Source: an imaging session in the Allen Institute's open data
# Some inhibitory cells near the surface of visual cortex carry a half-minute trace of running

About halfway through an hour of work, this mouse lost interest in its task. It largely stopped answering the pictures and began to alternate between fast runs and long rests. The rests exposed something that could not be seen during steady work. When the animal stood still, most inhibitory neurons in its primary visual cortex went quiet within seconds. One cell in eight, mostly close to the brain's surface, instead grew more active over tens of seconds, and it took about as long to subside once running resumed. These cells reflected how the mouse had spent the last half minute more than its present speed.

They lay within a network that was layered in other ways too. Upper cells mostly grew active between pictures, and cells driven by the pictures were commoner deeper down. The two kinds peaked seconds apart after the start of a run, and nearly all of them fell quiet when the mouse broke off a run to collect its reward.

## The cells and the experiment

Cortical inhibition comes from several families of neuron. Parvalbumin cells inhibit the cell bodies of excitatory neurons, and somatostatin cells inhibit their dendrites. VIP cells, common in the upper layers, inhibit somatostatin cells and are inhibited by them in return. Neurogliaform cells, prominent in layer 1, spread a slow and diffuse inhibition. In this five-month-old male mouse all the families made the calcium indicator jGCaMP8s. They could be watched together but not told apart, so every family name attached to a result below is an inference.

The account rests on 433 cells in a column of cortex 400 µm wide. They were imaged about eleven times a second at eight depths, from 36 µm, in layer 1, to 324 µm, near the border of layers 3 and 4. Activity is given as the percentage by which a cell's fluorescence exceeded its baseline, and changes are in percentage points.

The mouse stood on a running disc and watched eight natural pictures from its training set. One picture appeared for a quarter of a second, followed by half a second of grey, and repeated until another replaced it. Licking after a change earned water. On 186 occasions a picture was left out. Five minutes of grey screen preceded and followed the task, and a short film, shown ten times, ended the session.

In the first 25 minutes the mouse caught 59 of 66 changes, while licking at 21% of comparable repeats. In the last 20 minutes it caught 4 of 88. Between those periods, the time it spent standing rose from 12% to 50%, and its speed when moving rose from 23 to 44 cm/s. Its pupil and eye movements were not available, so running is the only gauge of arousal here.

## Slow cells fill up during rest and drain during running

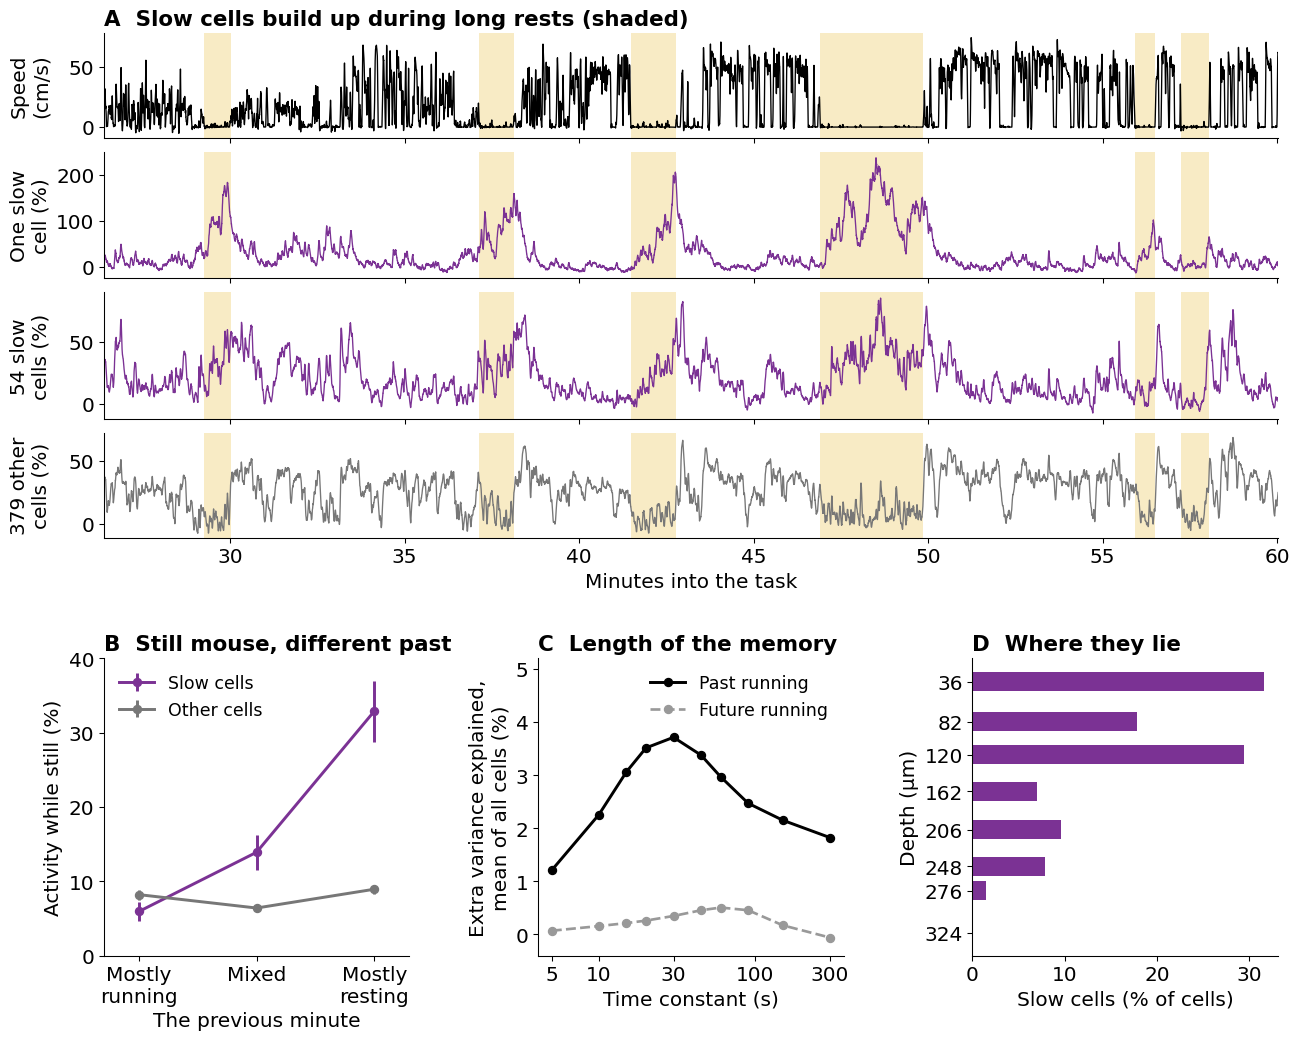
Over the last 34 minutes of the task, recent running explained more than a tenth of the variation in the activity of 54 cells, beyond what present speed, licking and the picture could explain. I call these slow cells. All 54 had the same sign: the more the mouse had been running, the quieter they were. The influence of the past faded with a time constant of about 30 seconds, and values from 20 to 45 seconds fitted nearly as well (panel C). Hardly any cell showed such a link to future running, and running records shifted in time produced at most three such cells.

In a standing mouse, slow cells sat at 6% after a minute spent mostly running and at 33% after a minute spent mostly resting (panel B). The other cells sat at 8% and 9%. Cells picked on one half of the period shown behaved the same way in the other half. The difference also carried over into running. At nearly equal speeds, slow cells stood at 45% after a restful minute and about 13% after an active one, although here the other cells differed too, at 50% and 34%. For a given past, about four in five slow cells were more active running than standing. The quick rise and the slow fall cancelled, leaving a median correlation with present speed of zero, so that measure alone would have called them indifferent to movement.

Slow cells made up 26% of the cells at 120 µm or above and 5% of those below (panel D). Their bodies were a little wider than those of other superficial cells, 13.6 against 12.0 µm. They were the extreme of a common tendency, since 87% of all cells leaned the same way.

Blood vessels also change with running and can alter fluorescence (Yogesh and colleagues, 2025). That may contribute to the weak, widespread tendency, but it explains the slow cells poorly. After long rest they were 22% brighter, while their nearest ordinary neighbours, typically 32 µm away, were 2% brighter and the surrounding mesh of fibres 7% brighter. The main weakness is the small number of rests. Only six lasted longer than 30 seconds, and the slow cells climbed clearly in four. No cell met the criterion in the first 26 minutes, when the mouse seldom paused.

Other work offers two leads. Running first depolarises and then hyperpolarises visual cortex (Shimaoka and colleagues, 2018). And some superficial interneurons, including one neurogliaform subtype, are most active in quiet, synchronised states; subtypes with that preference express more inhibitory receptors for acetylcholine (Bugeon and colleagues, 2022). My guess is that the slow cells include such neurons, held down by a neuromodulator whose effect builds during running and wears off in rest. The trace need not be stored in the cells themselves. They could be following a slow slide of the whole animal towards drowsiness.

## Upper cells favour the gaps, and picture cells lie deeper

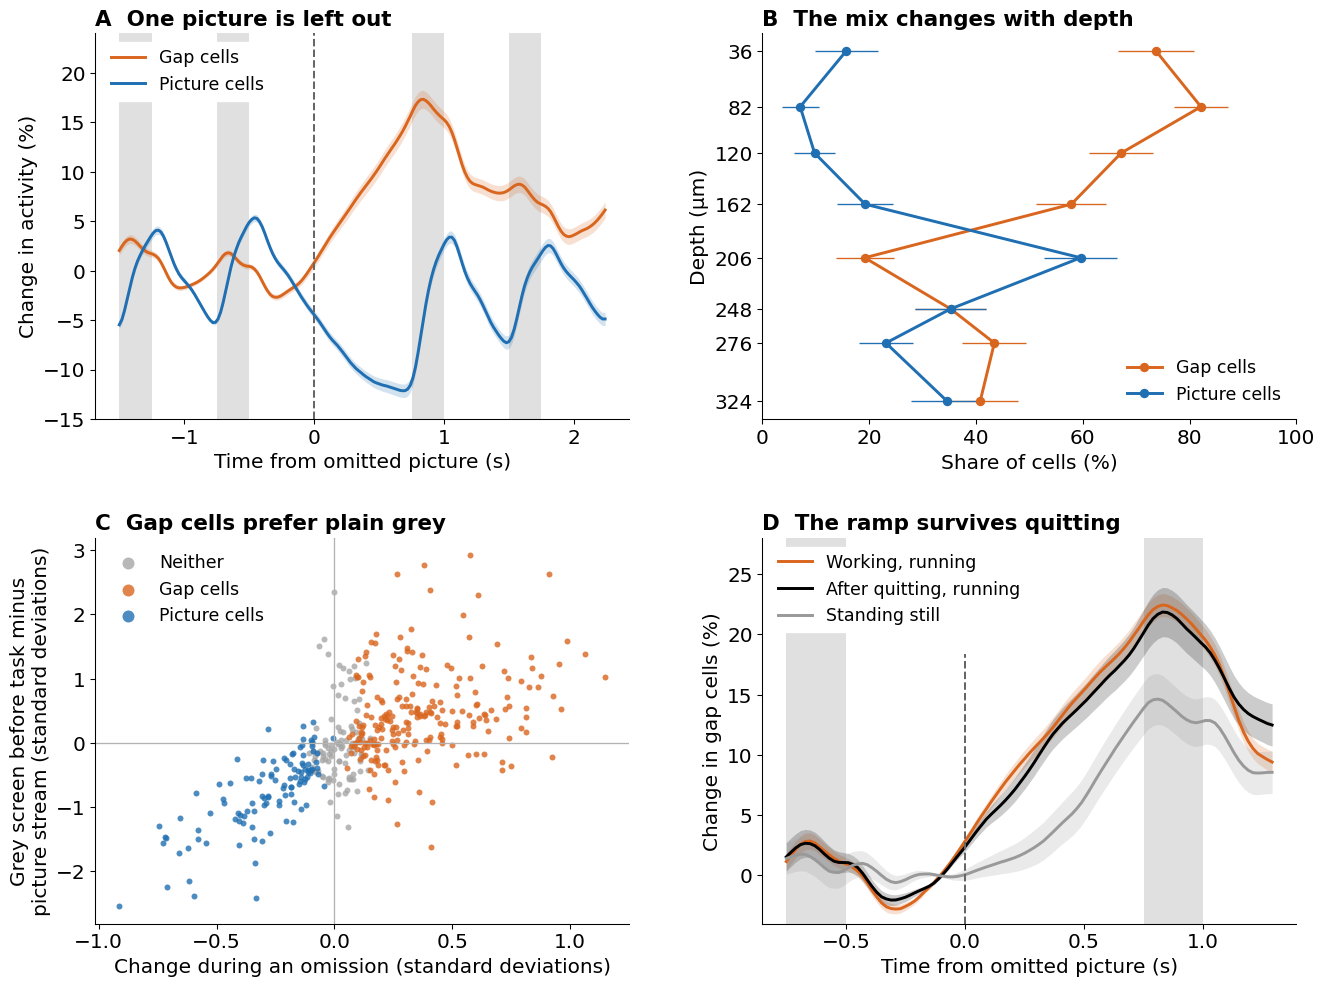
A missing picture pulled the network in two directions (panel A, where grey bars mark pictures). Activity rose in 226 cells, or 52%, which I call gap cells. It fell in 109, or 25%, which I call picture cells. Picture cells began to respond within about 50 ms of a picture's onset and peaked at 0.3 seconds. Gap cells climbed through the grey interval and turned downward about a tenth of a second after the next picture arrived. The groups are two ends of a continuum, but each cell's place on it was very stable, with a correlation of 0.97 between alternate omissions.

The mix depended strongly on depth (panel B). In the top 120 µm, 74% of cells were gap cells and 10% were picture cells. At 206 µm the balance reversed, to 19% and 60%. Deeper still, the two were closer to even, at 40% and 30%. The reversal was just as clear among the brightest cells, though it rests on one plane of 52 neurons. Stray light from nearby fibres cannot account for the picture cells, because those fibres brightened during an omission while the cells dimmed.

VIP cells are known to ramp up between familiar pictures and through omissions in this task (Garrett and colleagues, 2020). Many gap cells are therefore probably VIP cells, and the picture cells are probably somatostatin and parvalbumin cells driven by local excitation. But gap cells formed half of all the inhibitory cells seen, and 28 of the 38 in layer 1, where other families predominate. The ramp is probably not confined to the VIP family.

## The omission ramp looks like release from suppression

A cell that becomes active when an expected picture fails to appear might be signalling surprise. Three observations favour a plainer reading, in which each picture suppresses the gap cells and an omission gives them longer to recover.

First, the average ramp began about 0.3 seconds before the picture was due and passed that moment with hardly a bend. It rose at 17 points per second just before, and at 18 to 20 afterwards.

Second, gap cells liked grey even when no picture was imminent. At matched running speed, 76% of them were more active on the grey screen before the task than during the first minutes of pictures. Only 7% of picture cells were. Across all cells, this preference tracked the response to an omission with a rank correlation of 0.68 (panel C). Gap cells grew more active as the session went on, and against minutes 5 to 25 their share was only 53%. But when the pictures ended, 85% of gap cells were again more active on grey, and they stayed high for the full five minutes.

Third, the ramp did not need the mouse to be working (panel D). In the running animal it measured 17 points during good performance and 16 after the mouse had quit. The later running was faster, however, and in the eight late omissions at comparable speed the ramp was only about 10 points. Some contribution from engagement remains possible.

Movement clearly altered the timing. In a running mouse, gap cells rose by 4 points in the last 0.3 seconds before an ordinary picture. In a standing mouse they did not rise at all. An omission still produced a ramp, which started about half a second later and then climbed just as steeply. By then the picture was overdue, so in the standing mouse timing cannot separate recovery from surprise. What looks like anticipation of the next picture was a feature of the running state. A possible mechanism is that running adds steady excitation, which lets gap cells escape sooner from the inhibition left by each picture.

The ramp showed no sign of building with expectation. It was slightly larger after many repeats of a picture, but the mouse also ran more then, and with speed allowed for the correlation was 0.03. The film seemed to hold gap cells down too, though less than the flashed pictures did. In the running mouse they averaged 46% during the last minutes of pictures, 71% on the grey screen that followed, and 60% during the film.

## In a run, picture cells peak first and gap cells seconds later

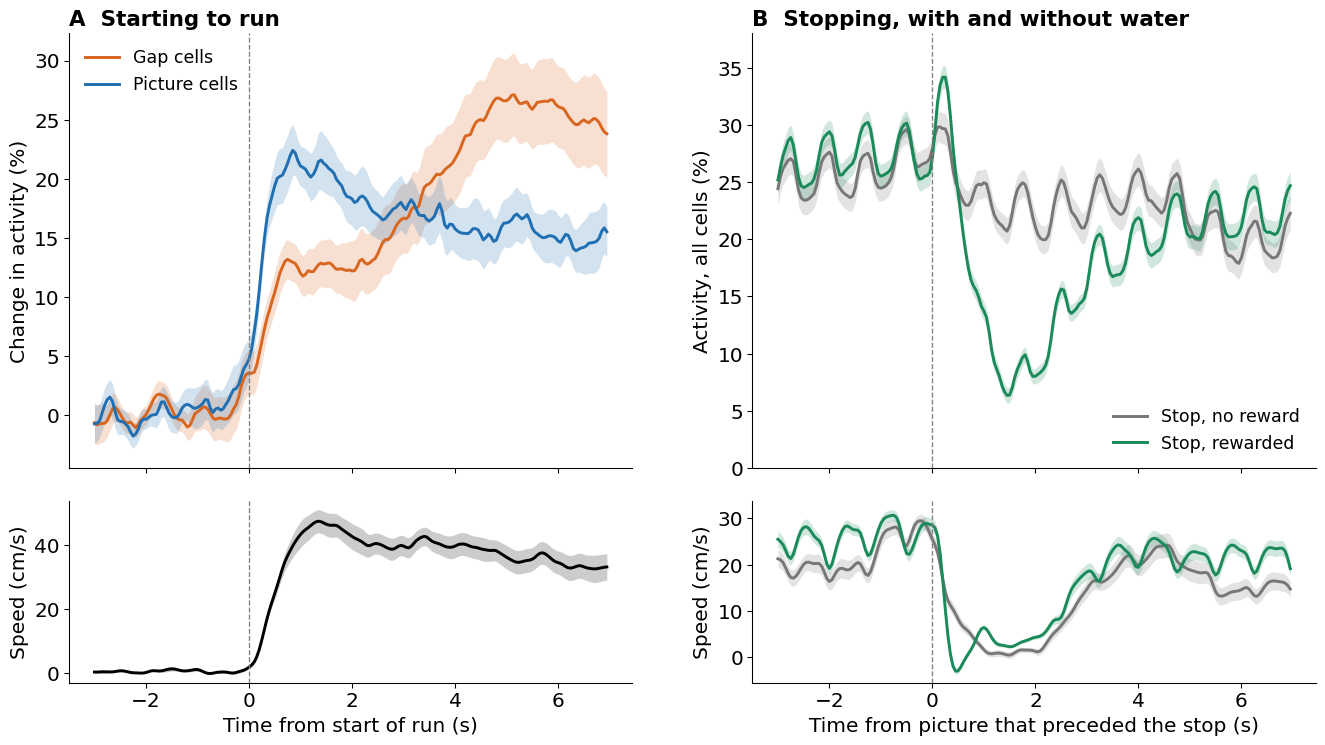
Activity rose with running in 72% of cells and fell in 9%. The link was weakest in layer 1, with a median correlation of 0.08, and strongest at 248 µm, where it reached 0.58. It weakened again in the deepest plane.

Both groups began to rise within a fraction of a second of the start of a run, but the response unfolded in two stages (panel A). Picture cells jumped by 22 points, peaked within a second, and then sagged as the first sprint eased. Gap cells rose on average by about 12 points, held there for nearly two seconds, and then climbed again to 27 points at five seconds. The mouse had reached its top speed well before this second climb began. The balance shifted from picture cells towards gap cells in 30 of 32 starts. It did so in most starts on the grey screen too, where picture cells gave only a brief burst and gap cells rose without a clear plateau. Sluggish calcium signals in gap cells would give a smooth rise, and are unlikely to produce the plateau and second step seen during the pictures.

In a well-known model, running excites VIP cells, which silence somatostatin cells. That model is known to fail when visual stimuli are present, since both families can then increase their activity (Dipoppa and colleagues, 2018). This session adds an order of events: the presumed targets of VIP inhibition peaked about four seconds before its presumed source. One possibility is that a fast wave of excitation drives the picture cells hardest, and their inhibition holds the gap cells back until slower neuromodulation tips the balance.

## Stopping for a reward quiets almost the whole network

A change of picture briefly gave 56% of cells a stronger response than a repeat did. When the mouse answered correctly, usually from a run, a deep trough followed. Activity fell in 374 cells, or 86%, and rose in only 11. It reached its lowest point 1.5 seconds after the change and had largely recovered by five seconds.

The mouse stopped to drink, so lost running is the obvious explanation, but an ordinary stop produced only about a quarter of the fall in the same time (panel B). In 68 rewarded stops, mean activity dropped from about 28% to 10%. In 68 unrewarded stops, with similar speeds before and after, it dropped from 27% to 22%. The difference appeared at all eight depths. What set rewarded stops apart was how quickly activity fell, for 10% is the usual level in a standing mouse, and a long ordinary stop approached it in about six seconds. Gap cells lost 22 points against 12 for picture cells, but they started twice as high, and both lost about three fifths of their activity.

Changes that the mouse ignored while running produced no trough. Neither did 45 bouts of unrewarded licking, although those had fewer licks and mostly occurred on the move. Brief halts with an unrewarded lick gave a dip of about 7 points. Rewarded stops were more abrupt than the others, and the decline was already under way when the water arrived, a little over half a second after the change. The trough therefore belongs to the whole act of halting, answering and drinking, and cannot be assigned to the water alone. Movement of the brain is an unlikely cause, because it should brighten some cells as it dims others, and here the surrounding fibres dimmed too.

In mice first learning an auditory task, reward activates most VIP cells across the cortex (Szadai and colleagues, 2022). Here the cells most likely to be VIP cells were quieted along with the rest, but only when the mouse had been moving. On the nine occasions when it answered from a standstill, mean activity rose from 6% to 15%, about twice the rebound that followed other equally quiet moments. Collecting a reward thus seems to cut short the extra activity that comes with running. My guess is that for a practised animal a predictable reward marks a pause in watching, during which the arousing input to visual cortex is withdrawn.

## Nearly every cell responds, and likeness follows depth

Hardly any cell was indifferent to everything shown. About 99% followed the pictures, their changes or their omission in some way, and 96% responded repeatably to the film. Very quiet neurons may never have been detected, so this describes the visible population.

The inhibition also carried detail. In 80% of cells the response depended on which picture was shown, including 73% of gap cells. The population's response to a single presentation identified the picture 99% of the time, on stretches of the session set aside for testing. At the end of an omission, more than a second after the last picture had vanished, it still did so 80% of the time. Guessing would achieve at most 16%. Lingering calcium could supply this persistence, so it is not evidence of a memory for the picture.

Sideways distance hardly mattered. With the effects of pictures and running set aside, cells at one depth fluctuated together with a correlation of 0.21 when less than 50 µm apart, and 0.20 when more than 300 µm apart. A vertical separation of 200 to 300 µm lowered this to 0.15. Picture preferences followed the same rule. Their similarity was about 0.24 within a plane at any distance, and about 0.09 between cells more than 100 µm apart in depth. The film revealed a slight sideways decline, from 0.31 to 0.26. This pattern would be expected if interneurons pool input widely across the cortex while each layer supplies a different mixture.

Gap cells fluctuated with one another at 0.25, picture cells at 0.17, and mixed pairs at 0.11. Much of this was shared with the surrounding fibres, and without that part mixed pairs were uncorrelated. If the two groups inhibit each other, as their alternation suggests, they probably do so on top of a shared drive that lifts and lowers both.

## What this suggests about the circuit

In this one mouse, activity in upper visual cortex shifted among different inhibitory cells on three time scales. Within each picture cycle it passed from picture cells, mostly deeper, to the gap cells that dominate near the surface, and back. Over the first five seconds of a run it moved from picture cells towards gap cells. Over half a minute, a mostly superficial minority tracked the accumulated balance of running and rest. The same picture, seen at the same speed, therefore met a different inhibitory network depending on what the animal had just been doing. Whether this changes what excitatory neurons pass on is unknown, since none were recorded. Molecular identification of the slow cells, together with a record of the pupil, would show whether they are a distinct type and whether they follow running itself or the arousal that outlasts it.

